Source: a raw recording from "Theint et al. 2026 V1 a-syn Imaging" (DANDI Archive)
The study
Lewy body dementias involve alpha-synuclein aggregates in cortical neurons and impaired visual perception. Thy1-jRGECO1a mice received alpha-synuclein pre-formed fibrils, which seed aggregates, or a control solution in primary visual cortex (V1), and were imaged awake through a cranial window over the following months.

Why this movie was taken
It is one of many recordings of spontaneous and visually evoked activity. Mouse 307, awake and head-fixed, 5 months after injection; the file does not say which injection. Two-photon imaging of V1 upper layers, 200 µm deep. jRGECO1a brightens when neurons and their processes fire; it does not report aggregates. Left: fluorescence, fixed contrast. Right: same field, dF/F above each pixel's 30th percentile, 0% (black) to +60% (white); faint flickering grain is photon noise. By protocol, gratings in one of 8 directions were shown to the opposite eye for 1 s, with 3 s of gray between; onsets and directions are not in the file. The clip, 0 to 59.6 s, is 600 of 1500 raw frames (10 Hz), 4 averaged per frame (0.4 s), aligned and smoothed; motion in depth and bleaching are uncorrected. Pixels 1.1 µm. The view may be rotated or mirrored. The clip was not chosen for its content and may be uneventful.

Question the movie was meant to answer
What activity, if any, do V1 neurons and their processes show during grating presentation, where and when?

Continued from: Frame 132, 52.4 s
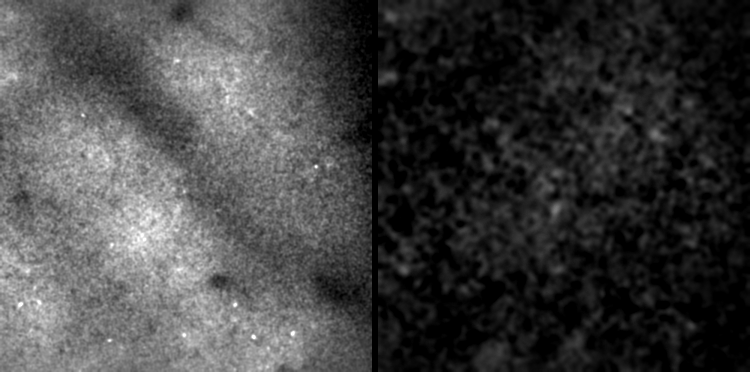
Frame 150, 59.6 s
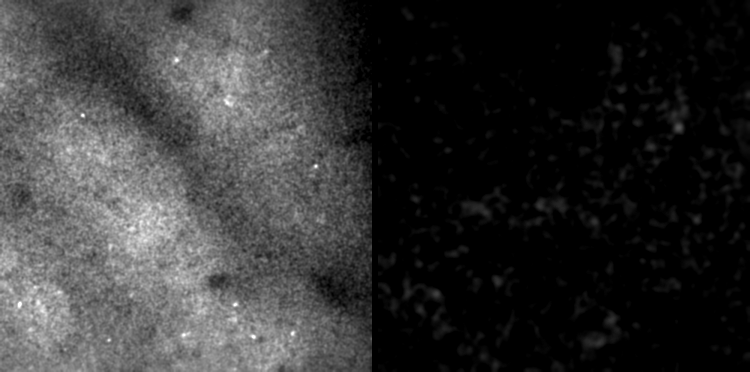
The neuropil passes through two more weak rises, and the clip closes at a mild low. The recovery at 52.4 s collapses by 52.8 s; signal then returns at 53.6 s only locally, in a patch across the vessel band and a zone on the near side, and is lost by 54.4 s. A broader rise builds slowly from 55.2 s to about 6% at 56.8 to 57.2 s, mostly around the upper vessel band, and is gone by 58.0 s, leaving small fluctuations until 59.6 s. Recurring input to dendrites and axons fits, although the last rise is slightly early for the 4 s rhythm.

Few cells join. Across the band, a ringed soma brightens at 53.6 s inside the raised patch and is lost by 54.8 s; a burst of spikes is possible, but its resting outline goes too. A near-side corner source at 58.4 s likewise comes and goes with its body. Another body across the band is sharp at 59.6 s despite weak dF/F, which suggests a change of depth.

Overall, the neuropil tends to rise with the 4 s grating cycle, which supports a visual response, while somatic firing is sparse and uncertain. Arousal or movement tied to each grating remains possible, and nothing here identifies the injection.

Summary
In layer 2/3 of V1, synaptic and axonal input raises calcium in the neuropil, while each grating normally makes only a few tuned neurons spike. jRGECO1a reports both, and in V1 neurons of anaesthetized Thy1-jRGECO1a mice it loses half its signal in about 0.11-0.18 s (PMC6181368), less than one frame here. The network starts near baseline, then neuropil calcium rises and falls repeatedly across much of the field, by up to 18%. The main crests come near 1.2, 5.2, 9.6, 14.0, 22.0-22.8, 25.6-26.4, 30.0, 33.6-34.4, 36.8, 41.6, 42.8-43.2, 48.8, 50.0 and 56.8 s. The rise expected near 18 s is only a faint bump, and late waves are weaker, partly perhaps because bleaching is uncorrected.

Few somata join. The round source at 28.4-30.0 s and the pair at 36.8-37.6 s are the best candidates for spiking, because they fade smoothly over about a second. Other sources, such as the corner cells at 41.6 and 50.8 s, may be bursts or bodies crossing the plane. Field-wide lows fall below the 30th percentile used as baseline, which itself includes some activity, so several may simply be quiet; the deepest, at 24.8 s, is about 12% below.

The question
The movie answers this in part. Folded on the protocol's 4 s cycle, the whole-field signal peaks consistently (p about 0.002 when cycles are shuffled), with a higher mean in the crest window than around the trough in 13 of 15 cycles. Locking is clearer in the first half than in the second. Two spontaneous recordings of this mouse show no such rhythm, while two of three other mice viewing gratings do. This supports a visual response carried mainly by fine processes. The cycle-locked rise is larger around the upper vessel band (about 6% in that half of the field) than in the opposite quarter (about 3%), whereas fluctuations outside the rhythm are nearly even. Onsets are not known, so latency cannot be given, and arousal or movement triggered by each grating could contribute. The compact sources are not detectably locked to the cycle. Direction tuning and any effect of fibrils cannot be judged.

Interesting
1. Neuropil rises while few somata do, as at 13.6-14.0 and 50.0 s. In other mice, layer 2/3 neuropil responds to gratings more reliably than nearby cells (PMC5519560). Input may reach this patch without driving much local spiking, or active cells may lie outside the plane. Moderate confidence in the pattern, low in the cause. Test with volumetric imaging, or separate somatic and axonal indicators, aligned to grating onsets.

2. The whole field can reverse within single frames, as at 42.4 and 49.2 s, and the same mouse does this without gratings. Sharp falls are within the speed of indicator decay and bring no more change in fine structure than steady moments do; sharp rises bring more. Rises may therefore light up extra cells, or come with refocusing, and a ringed soma that returns in the 42.4 s low shows that depth does matter at times. Low confidence in the balance. Test with a calcium-insensitive reference fluorophore, rapid z-stacks, and pupil and running records.

3. A few bright points persist from 0.0 to 59.6 s, including one on each side of the vessel band. In other studies jRGECO1a accumulates in lysosomes (PMC4846379), and lipofuscin also fluoresces; either is plausible, and neither indicates aggregates. Low confidence in identity. Test with spectral imaging, then LAMP1 and phosphorylated alpha-synuclein staining of the same tissue, including control-injected mice.

